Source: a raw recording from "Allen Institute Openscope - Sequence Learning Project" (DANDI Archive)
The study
Head-fixed mice passively watch three 2 s natural movie clips (A, B, C: greyscale close-ups of mice and their surroundings) while two-photon microscopy images four visual cortical areas at two depths each. It asks whether cortical neurons come to predict a learned sequence, and whether this is common to several areas.

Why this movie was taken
It is one recording of many, not chosen for what it shows. Awake male mouse 684475 (102 days, Cux2-CreERT2;Camk2a-tTA;Ai93) is in a training session, 16 min in, repeats 164-174 of 500, with no earlier training on record. Field: posteromedial visual cortex (PM), 175 µm deep. GCaMP6f in upper-layer excitatory neurons brightens when a cell fires. Left: fluorescence. Right: the same field as dF/F against each pixel's median in this clip, black 0% to white +59%. 142 frames over 59.26 s, about 0.42 s apart, each averaging 4 raw frames, so fast events are blurred; 1.21 µm per pixel. Clips run back to back: A is already on at 0 s, B starts at 0.8 s, C at 2.8 s, A at 4.8 s, and so on every 2 s. Recorded running speed is 0 throughout. Images are smoothed and motion-corrected; flickering speckle is noise. Cells active for most of the clip may look dim on the right.

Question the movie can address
Which cells, if any, brighten, when, and is there any relation to the clips?

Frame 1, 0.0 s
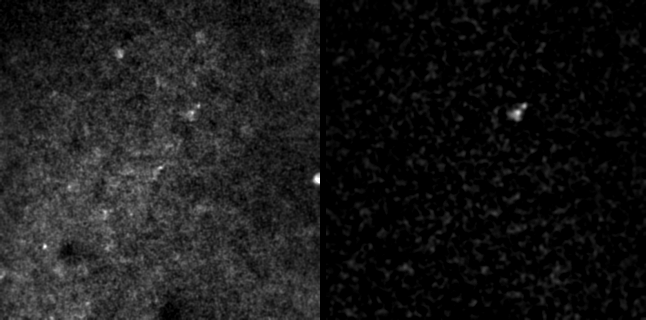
The tissue is layer 2/3 of posteromedial visual cortex, where excitatory pyramidal neurons receive input from primary visual cortex and feedback from other areas. When one of these neurons spikes, calcium enters through voltage-gated channels and binds GCaMP6f, which brightens within tens to hundreds of milliseconds and fades over several hundred more, so the signal is a delayed trace of firing. In other recordings, upper-layer firing is sparse, with each neuron driven by a few image features or by behavioural state. The experiment asks whether repeating A, B, C lets neurons anticipate the next clip. This mouse is in its first recorded training, already past 160 repeats, and is not running.

Now, late in clip A, the population is nearly silent except for one compact source above the centre of the field, well above its own median. It has a soma-like body with a small bright neighbour, probably a proximal dendrite, though a second structure is possible. Its calcium was already raised when the clip opened, so its onset, and any link to A, is unknown. The intense spot at the lateral edge of the field is dark in dF/F, so it is merely at its usual level: a steadily active or indicator-filled cell would look alike. The dark gaps are probably blood vessels.

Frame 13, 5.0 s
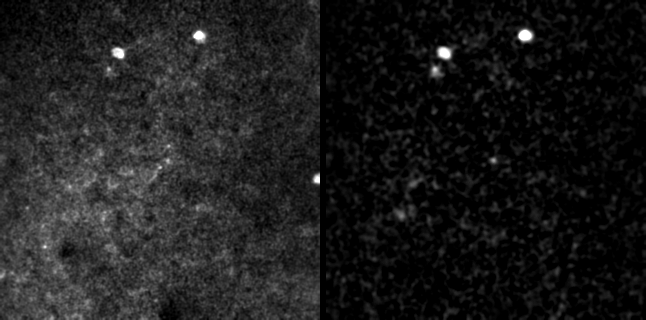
Two layer 2/3 neurons have now fired strongly, one after the other. The first, in the upper field, was a dim resting soma at 3.4 s, saturated by 3.8 s, 1.0 s into clip C, and remains so at 5.0 s. The second, across from it, joined only between 4.6 and 5.0 s, alongside a weaker neighbour that may be another soma or a process. Signals this large probably reflect spike bursts.

The first response began within C. The second may have started late in C, since A has been on for only 0.2 s and GCaMP6f lags firing, but a fast response to A's onset is possible. One cycle cannot separate shared drive from coincidence.

Earlier, puncta and short curved segments on the far side of the field from the second neuron lit together at 2.1 s, 1.3 s into B, and cleared by 2.9 s, probably branches of one neuron firing briefly. A corner source flared from late B into C and faded by 4.2 s; two others, cut off by the field's edges, were bright around 4.2 s. The initially active cell had cleared its calcium by 1.7 s. Activity is sparse and passes between different cells.

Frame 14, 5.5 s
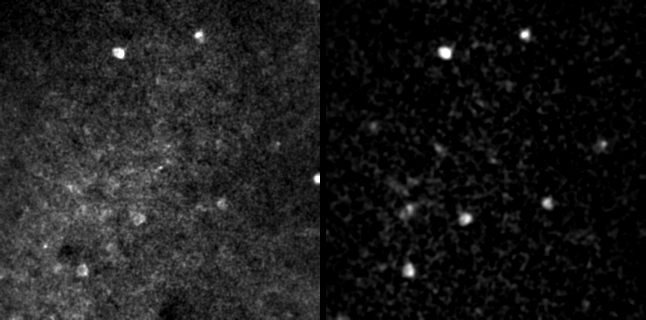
Three layer 2/3 neurons in the lower half of the field have fired within the same frame interval, the most synchronous event so far. At least one shows a ring-like soma, as expected when GCaMP6f stays out of the nucleus, so these are cell bodies rather than passing processes. A weaker source near the lateral edge and a patch beside the leftmost group also rose; that patch was already faintly raised at 5.0 s.

Clip A is now 0.7 s old, so a shared visual response to its opening is plausible given GCaMP6f's lag. A brief arousal change or coincidence could do the same without running. Recurrence after the next A, at 10.8 s, would help separate these.

The neuron that fired during C is dimming, probably as calcium is cleared after its firing slowed. The second remains intense while its weaker neighbour has faded, which fits a separate cell, or a thin process clearing calcium faster than the soma.

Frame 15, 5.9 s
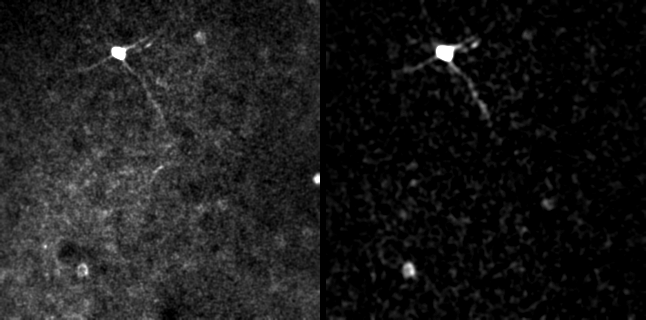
The second upper neuron has intensified sharply, and calcium signal now lights several of its processes, including one about 100 µm long. They have become visible rather than grown. Another burst probably sent action potentials back into its dendrites, opening calcium channels there, although a thin branch could be axon. None of the lit branches runs through the place where its weaker neighbour glowed at 5.0 s, so that neighbour is more likely a separate cell.

The synchronous event in the lower field was brief. One of its three neurons has returned to background, another is barely above it, and only the third, by the vessel, stays bright with a clear ring. The lateral source and the neuron that fired during C have also nearly faded, as GCaMP6f would after firing slowed. A small shift in depth could contribute, because the vessel's outline changed too.

Clip A is now 1.1 s old. Activity has diverged between cells, so any shared drive was short, and its link to A remains untested.

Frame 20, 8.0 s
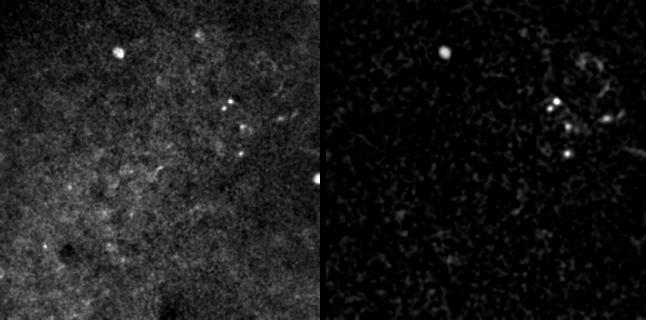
The group of small structures on the far side of the field from the strongly active neuron has taken up calcium again, one cycle after it first lit, all between 7.6 and 8.0 s. Four compact puncta, smaller than the active somata, lie near short elongated segments and faint curved ones, in the same places as at 2.1 s. The simplest reading is one neuron, its soma probably outside this plane, firing and lighting several dendrites where they cross it. Axonal boutons, or a few neurons firing together, are also possible. Clip B is 1.2 s old, against 1.3 s last time, so drive by B's content becomes plausible, though two repeats could be chance.

The upper neuron's processes mostly faded by 6.3 s and were gone by 6.7 s, as thin branches clear calcium fast. Its soma stayed intense into B, dimming clearly only at 8.0 s: firing may have continued, or display saturation hid an earlier decline.

The ring-shaped neuron by the vessel brightened again at 6.3 s, late in A, then faded by 7.1 s, so it probably fired again after the synchronous event.

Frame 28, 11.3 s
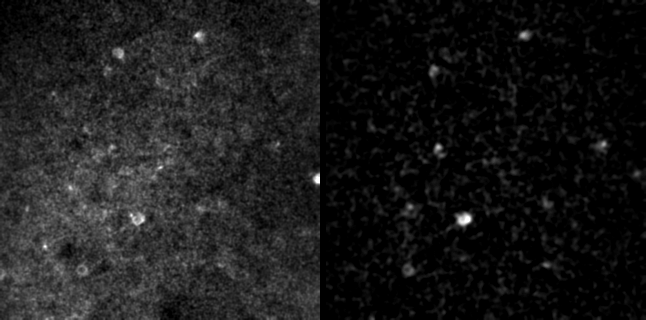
Several neurons have become active together again just after clip A's onset, the recurrence this cycle could test. A is 0.5 s old, and between 10.9 and 11.3 s one lower-field soma brightened strongly, with a ring around its nucleus, while a fainter ring-shaped soma by the small vessel and several weaker sources also rose. The small neighbour of the strongly active upper neuron has lit too, since 10.9 s, while that neuron stays near rest, so the neighbour is a separate cell, again active at A's opening. The similar phase last cycle favours a visual response, though two cycles cannot exclude coincidence or arousal.

The upper soma that fired during the previous C began rising at 10.5 s, before A, was saturated at 10.9 s and is fading. It was at rest at 10.1 s, a phase at which it was already intense last cycle, so its timing near the end of C is loose.

The puncta were gone by 9.2 s, fitting one brief event, and the corner source flared again at the B-to-C boundary. C was otherwise quiet apart from weak sources and a small renewed rise in the strongly active upper neuron at 8.8 s.

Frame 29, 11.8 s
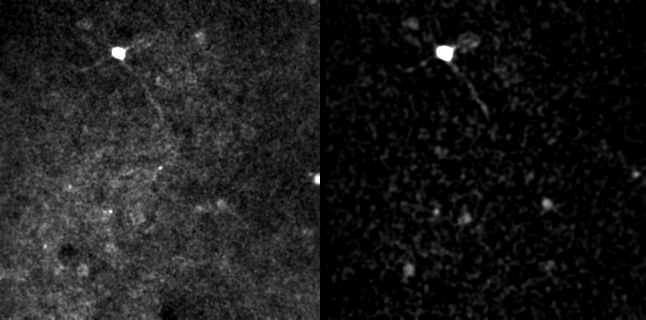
The second upper neuron has fired hard again at almost the same point in clip A. Its soma was near its usual level at 11.3 s and is now saturated, with calcium again filling several processes, including the long one running more than 100 µm toward mid-field. A burst with spikes spreading back into the dendrites remains the likeliest cause. A is 1.0 s old, against 1.1 s when these processes lit last cycle, which makes a response to A's early content more plausible. The match is not exact, however: last cycle the soma was already bright 0.2 s into A, whereas this rise came only after 0.5 s. Two cycles cannot exclude coincidence.

The lower-field soma has fallen to less than half its peak signal, as after a brief burst, and the earlier upper responder has faded. The ring-shaped neuron by the vessel and a lower-field soma on the lateral side have brightened modestly, though a small depth shift could affect such weak signals. As last cycle, the co-active cells quickly diverge.

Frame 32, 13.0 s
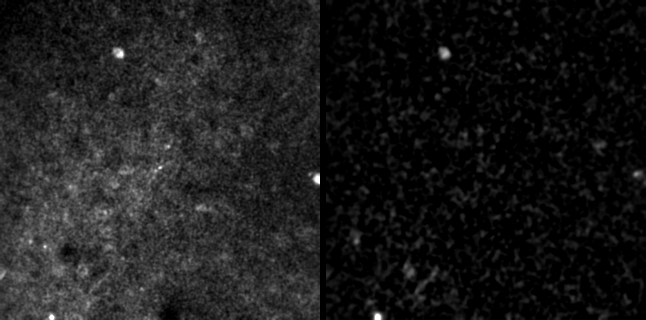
The ring-shaped neuron by the small vessel has fired strongly late in clip A, for the second cycle running. Its calcium was only modestly raised at 11.8 s, saturated the display at 12.2 s around a dark nucleus, and had dropped to about its earlier modest level by 12.6 s, as after a brief burst. A was 1.4 s old at the peak, against 1.5 s when apparently the same cell re-brightened last cycle. This makes a response to later A content more plausible, though two repeats still allow coincidence.

The strongly active upper neuron cleared calcium from its processes by 12.2 s, while its soma stayed intense to 12.6 s and was clearly dimmer at 13.0 s. Last cycle it remained intense well into B, so this firing episode was probably shorter.

A compact source at the field's lower edge is bright only at 13.0 s. B is just 0.2 s old, so late-A or spontaneous firing is likelier than a B response, but tissue shifting across the edge is possible.

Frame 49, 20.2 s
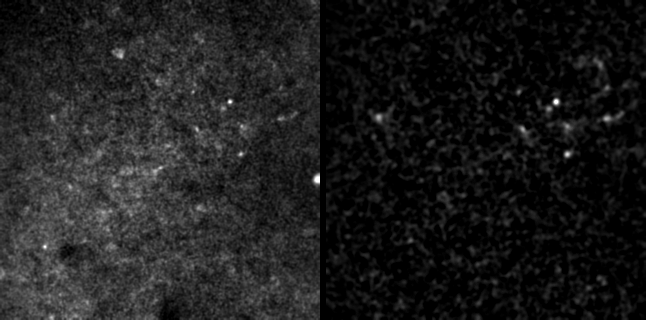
The group of small structures has now taken up calcium in clip B in four cycles out of four. Its puncta, elongated and curved segments light together at 20.2 s, 1.4 s into B; they also lit at 13.9 s, 1.1 s into B, and at 2.1 and 8.0 s at 1.3 and 1.2 s. At 18.9 s they were dark. Drive by B's content is now the better explanation, and the repeated joint lighting favours one neuron's dendrites or axon, though jointly driven cells remain possible. A soma beside them and the corner source were also active again near the end of B, at 14.7 s.

The upper neuron first seen firing in C was saturated at 16.8 s, just as C gave way to A, as in each earlier cycle. Late-C drive and anticipation of A cannot be separated here.

Clip A again recruited its early cells, including the small neighbour at 17.2 s and a lateral lower-field soma at 17.7 s. The ring-shaped neuron by the vessel saturated at 18.1 s, 1.3 s in, its third late-A response. The strongly active upper neuron, however, stayed unraised throughout A and rose only moderately at 19.3 s, in B, so its drive by A is unreliable.

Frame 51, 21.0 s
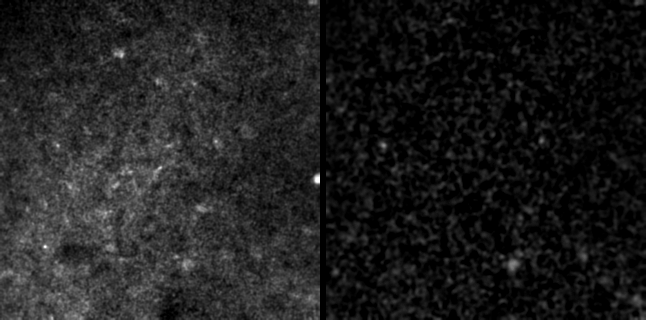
The group of small structures has cleared its calcium within one frame interval. Almost nothing of its puncta and segments was left at 20.6 s, and they are dark at 21.0 s. Together they rose and fell, which again suggests one brief burst shared along a neuron's processes, whose small volume lets calcium fall quickly. The drop was steeper than in the first cycle, when traces lingered, so firing may have been shorter. A slight depth shift may also have helped hide such thin structures, since the vessel's outline varies too.

The population is now nearly silent as B passes into C. A soma-sized source in the lower field has risen modestly at 21.0 s, with a fainter neighbour. C is only 0.2 s old, so late-B or spontaneous firing is likelier than a response to C, and one weak frame cannot establish either. A small source on the opposite side of the field from the puncta outlasted them to 20.6 s, then faded, so not all activity ended together.

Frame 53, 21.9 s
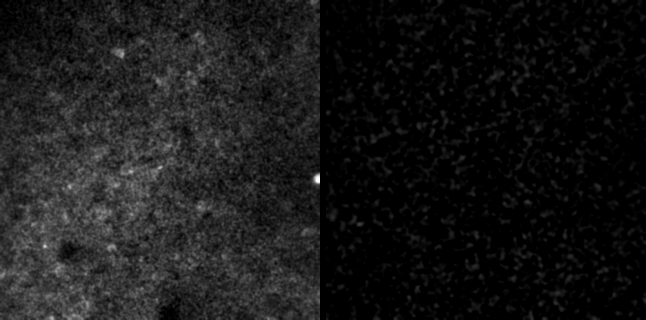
Layer 2/3 here has fallen almost silent midway through clip C, with no soma or process clearly above its usual level at 21.9 s. The lower-field source that rose modestly at 21.0 s was back to background by 21.4 s, as was its fainter neighbour. Such a short, weak signal fits a few spikes followed by calcium clearance, and because it did not build as C continued, it gives no support for a response to C. A slight depth shift could have contributed, since the small vessel's outline sharpened over the same interval.

C is 1.1 s old. Its middle is usually quiet, but not always: in the first cycle the upper neuron and a cell at the field's edge were already bright 1.0 s into C. Drive at this phase is therefore weak or unreliable rather than absent. Silence in calcium does not exclude isolated spikes, nor subthreshold input. The upper neuron that tends to fire near the C-to-A boundary is still at rest, so the test of a fourth recurrence lies ahead, around 22.8 s.

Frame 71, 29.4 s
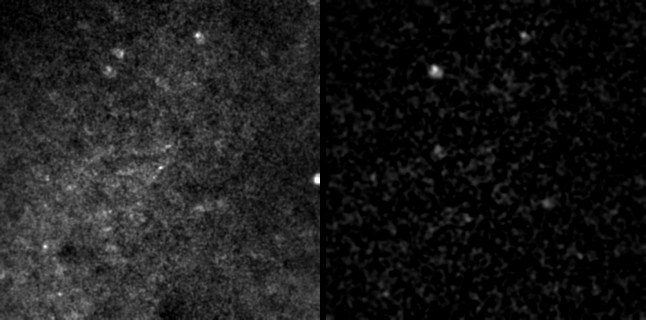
The upper neuron tied to the C-to-A boundary has fired near that boundary in two more cycles, making five of five. It was bright at 22.7 and 23.1 s and at rest from 24.4 to 26.9 s. At 28.2 s, 1.4 s into C, it was saturated, and it is fading now. Since it was bright before A began, late-C content or anticipation of A explains this better than A's onset, but clips in fixed order cannot separate the two.

The soma that lit at 23.1 s and again at 29.0 s, still bright now 0.6 s into A, is the small neighbour of the strongly active neuron, which itself stayed at rest. The neighbour has now fired at A's opening in all five cycles, a more regular response than the large bursts beside it.

The B-linked fine structures lit for a fifth time at 26.1 s, 1.3 s into B, and the soma beside them saturated at 26.5 s, outlasting them. The corner source flared at the same B-to-C boundary, and an edge source late in C, both close to earlier phases, so clip drive is plausible there too. A faint rise by the small vessel at 24.4 s is at most a weak response of the late-A neuron.

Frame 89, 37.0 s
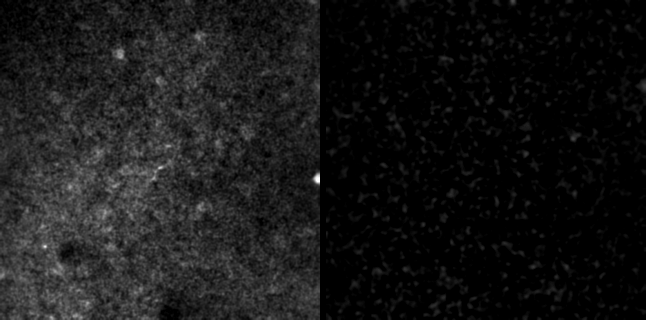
The group of fine structures has taken up calcium in clip B for a sixth time in six cycles. At 31.9 s, 1.1 s into B, its puncta and a curved segment lit together, then were dark by 33.2 s. Coincidence is now unlikely, and drive by B's content, probably onto one neuron, fits best. The corner source flared again near the B-to-C boundary, at 32.8 to 33.2 s.

Clip A's cells kept to their order. At 34.9 s the C-to-A neuron saturated, its sixth boundary of six. At 35.3 s, 0.5 s into A, the small neighbour, a mid-field soma and a lateral lower-field soma were up together, and the lateral soma peaked at 35.7 s. The ring-shaped neuron by the vessel fired strongly at 30.3 s and again at 36.1 s, 1.5 and 1.3 s into A. This early-then-late progression suggests that different cells follow different moments of the clip.

The strongly active upper neuron was unraised in both A clips, so its drive is the least reliable. Now, 0.2 s into B, the population is nearly silent.

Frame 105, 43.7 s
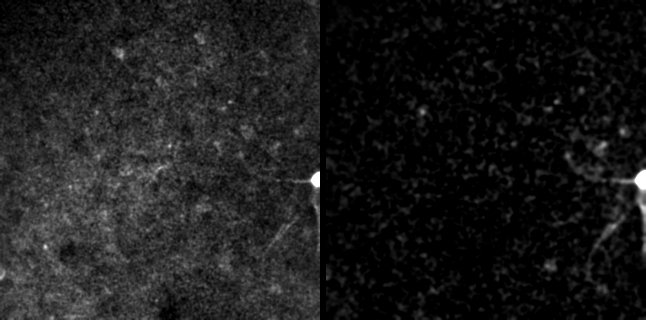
The neuron cut off by the lateral edge has fired intensely, probably in a burst with spikes spreading into its dendrites. Its soma was at its usual level at 42.4 s and near saturation at 42.9 s, only 0.1 s into B, too early for B to be a likely cause. By 43.7 s calcium filled several processes, one traceable more than 100 µm away. Tissue drift alone would not light such distant branches. Its steady brightness thus belongs to a living, responsive neuron, whether from high baseline firing or abundant indicator.

The ring-shaped soma by the small vessel was bright from 42.0 to 42.4 s, late in A as before. Beside it in time, the compact soma active at the start of the recording lit again at 42.0 s, at the same phase of A. The lateral lower-field soma was bright at 41.6 s, 0.8 s into A, its usual moment. The corner source flared at 38.7 to 39.1 s, across the B-to-C boundary.

The B-linked fine structures stayed dark through 37.8 and 38.2 s, so this response failed for the first time. The C-to-A neuron and the strong neuron's small neighbour also failed around 40.8 s, so these links are frequent but not obligatory.

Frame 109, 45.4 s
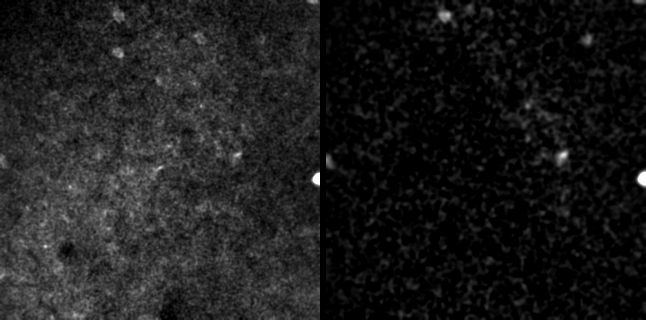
The B-linked fine structures have taken up calcium for a seventh time in eight B clips. Their closely spaced pair was faintly raised at 43.7 s, the group was bright at 44.1 s, 1.3 s into B, still lit at 44.6 s and dark by 45.0 s. After the failure last cycle, this fits a reliable but not invariable drive by B's content.

The edge neuron's processes nearly vanished by 44.1 s, just as these puncta brightened. The two therefore probably belong to different cells. Its soma remains saturated at 45.4 s, because firing continues or because calcium clears more slowly there and saturation hides the decline.

The soma beside the puncta fired at 44.6 s, 1.8 s into B, again peaking after them as it did at 26.5 s, so it is probably a separate cell driven by later B content. The corner source flared at 45.0 s, 0.2 s into C, and is fading now; late-B drive and anticipation of C remain inseparable.

Several other weak or moderate sources have risen 0.6 s into C. One, near the top of the field, also rose 0.4 to 0.7 s into C at 9.2 and 39.5 s, which hints at a response to early C content; the others have no such history.

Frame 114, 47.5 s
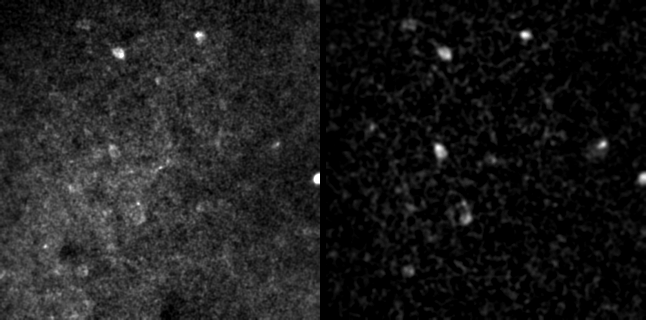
Several layer 2/3 neurons have become active together early in clip A, as in most earlier cycles. At 47.5 s, 0.7 s into A, the strongly active upper neuron, a mid-field soma, a ring-shaped soma below it and weaker sources all rose within one frame interval; most were at rest at 47.1 s. The same mid-field soma rose between 0.5 and 0.9 s into A in five earlier clips, so shared drive from A's early content gains support, although the cast varies and arousal remains possible. The strong neuron's small neighbour had lit sooner, at 47.1 s, 0.3 s into A, its usual moment.

The C-to-A neuron began rising 1.4 s into C, saturated at 46.7 s with short processes lit, and is now dimming. It fired before A began, so after its single failure last cycle, its link to late C or anticipation of A holds. The strongly active neuron shows no clearly lit processes yet.

Most sources raised early in C had faded by 45.8 s, when a cell cut off by the opposite edge was bright, 1.0 s into C, as in the first cycle. The edge neuron is dimming, consistent with slow somatic calcium clearance.

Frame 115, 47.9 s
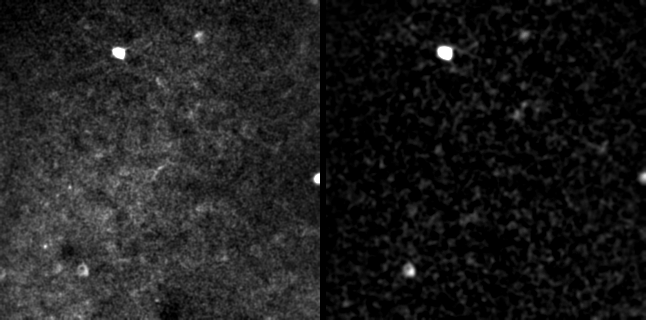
The strongly active upper neuron has fired hard again in clip A. Its soma rose at 47.5 s and is now saturated, 1.1 s into A, with faint calcium in short processes at its base. Its processes lit at 1.1 and 1.0 s into A in the first two cycles, so drive by A's early content gains support. Its absent responses in the five A clips between suggest that this drive does not usually trigger a burst.

The ring-shaped neuron by the small vessel was faint at 47.5 s and is now clearly brighter around its dark nucleus. This fits its late-A link, as earlier peaks came 1.3 to 1.6 s in.

The co-active mid-field soma and the ring-shaped soma below it are back near background, and the lateral source nearly so. As before, the shared event was brief; such a fast somatic drop may also include a slight depth shift. The C-to-A neuron is clearing its calcium.

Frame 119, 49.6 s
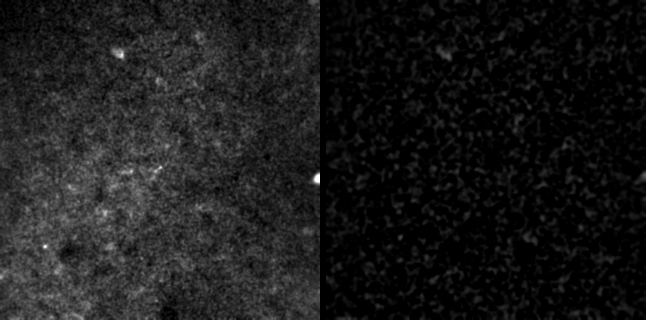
Layer 2/3 has returned to near silence as A gives way to B, after two neurons peaked late in A. The ring-shaped neuron by the small vessel was still bright at 48.3 s, 1.5 s into A, and at background by 48.8 s, a brief response at its usual phase that strengthens its late-A link. A compact soma above mid-field, with a small bright neighbour, was faint at 47.9 s, peaked at 48.3 s and was gone by 49.6 s. It is probably the cell active at 0.0 and 42.0 s, both 1.2 s into A, so late-A drive is plausible for it too, though it was weak or silent in other cycles. Its neighbour has lit without it in C, at 15.6 and 28.2 s, so it may belong to another cell.

The strongly active upper neuron dropped steeply by 48.3 s, lost its visible processes and then faded slowly, as expected when a burst stops and its calcium is cleared. In the first cycle it stayed intense into B, so this episode was shorter.

The edge neuron is almost back to its usual level. B is only 0.8 s old, so the still-dark B-linked structures are not yet overdue.

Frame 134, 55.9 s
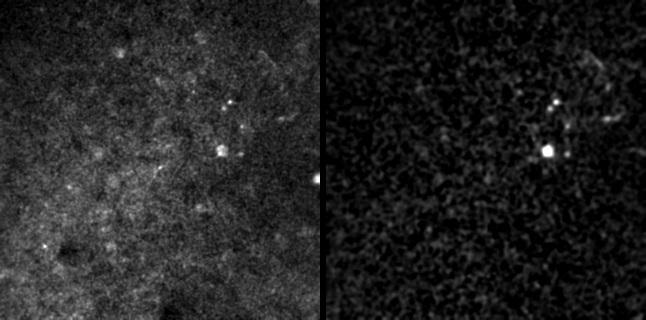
The B-linked fine structures have taken up calcium for an eighth time in ten B clips, again at their usual phase. Closely spaced puncta and elongated segments are lit at 55.9 s, 1.1 s into B. They stayed dark at 50.0 and 50.4 s, so the previous response failed. The soma beside them is saturated now; it rose without them late in B at 50.4 s and peaked at 50.9 s, just after B ended, as it has near the end of most B clips, so it is probably a separate neuron also driven by B.

The C-to-A neuron fired again: at rest at 51.7 s, saturated by 52.1 s, 1.3 s into C, and fading by 53.8 s. Since it rose well before A began, late-C drive or anticipation explains it better than A's onset. The A-linked upper neuron rose only moderately, 0.2 to 1.0 s into A, without visible processes, while its small neighbour lit at 53.0 s as usual. The ring-shaped neuron by the vessel stayed at rest, its clearest late-A failure.

Farther out, a compact source with one process flared at 50.4 s and was gone by 51.7 s, a brief event not yet tied to B.

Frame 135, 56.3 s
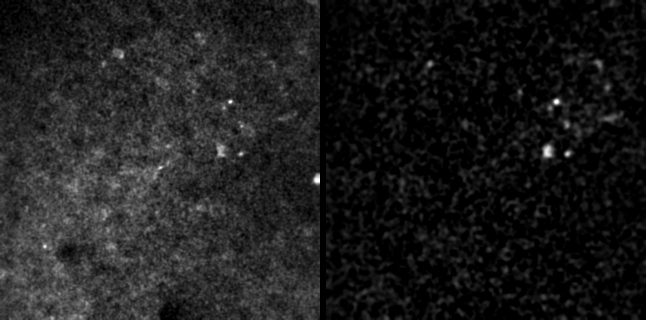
The B-linked fine structures are losing calcium unevenly, 1.5 s into clip B. One punctum of the close pair is still bright while its partner and the elongated segments have faded, and the punctum beside the soma-sized source has brightened. A single burst in one neuron would normally light and dim its processes together, so this slightly weakens the one-neuron reading. Differing branch volumes and calcium clearance, or a slight depth shift, could still produce it: the vessel's outline sharpened too, and such thin structures move easily in and out of the plane.

The neighbouring soma-sized source has dropped from saturation but remains clearly raised, as expected when firing slows and a soma's larger volume clears calcium gradually. Over many B clips it has kept its own time course, usually peaking after the puncta, consistent with a separate neuron.

A small source near the A-linked upper neuron rose weakly, too little to tie to B. Elsewhere the population stays quiet, with C still 0.5 s away.

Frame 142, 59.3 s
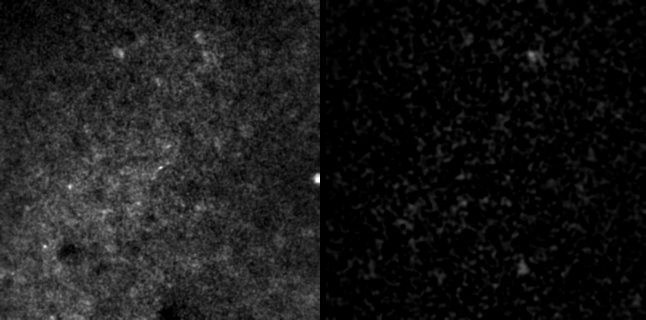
The soma-sized cell beside the B-linked fine structures brightened again late in B, which fits renewed firing. It saturated at 56.7 s, 1.9 s into the clip, then was nearly at background by 57.2 s, though a depth shift may have sharpened both changes. The puncta had mostly faded by 56.7 s, which strengthens the case for a separate neuron. The corner source flared at its usual B-to-C boundary, preserving that link.

C again drove little visible activity, with the field quiet at 58.0 and 58.4 s. The C-to-A neuron rose at 58.8 s, just as A began and too early for A to have driven it, but only to about half the display range and for one frame. Its tie to this boundary therefore held, with a weaker and briefer response than before. A compact far-side source rose in the same frame. By 59.3 s both had faded, and another upper source and a lower-field source are weakly raised, 0.5 s into A. Early-A drive is possible, but the recording ends before any burst could develop.

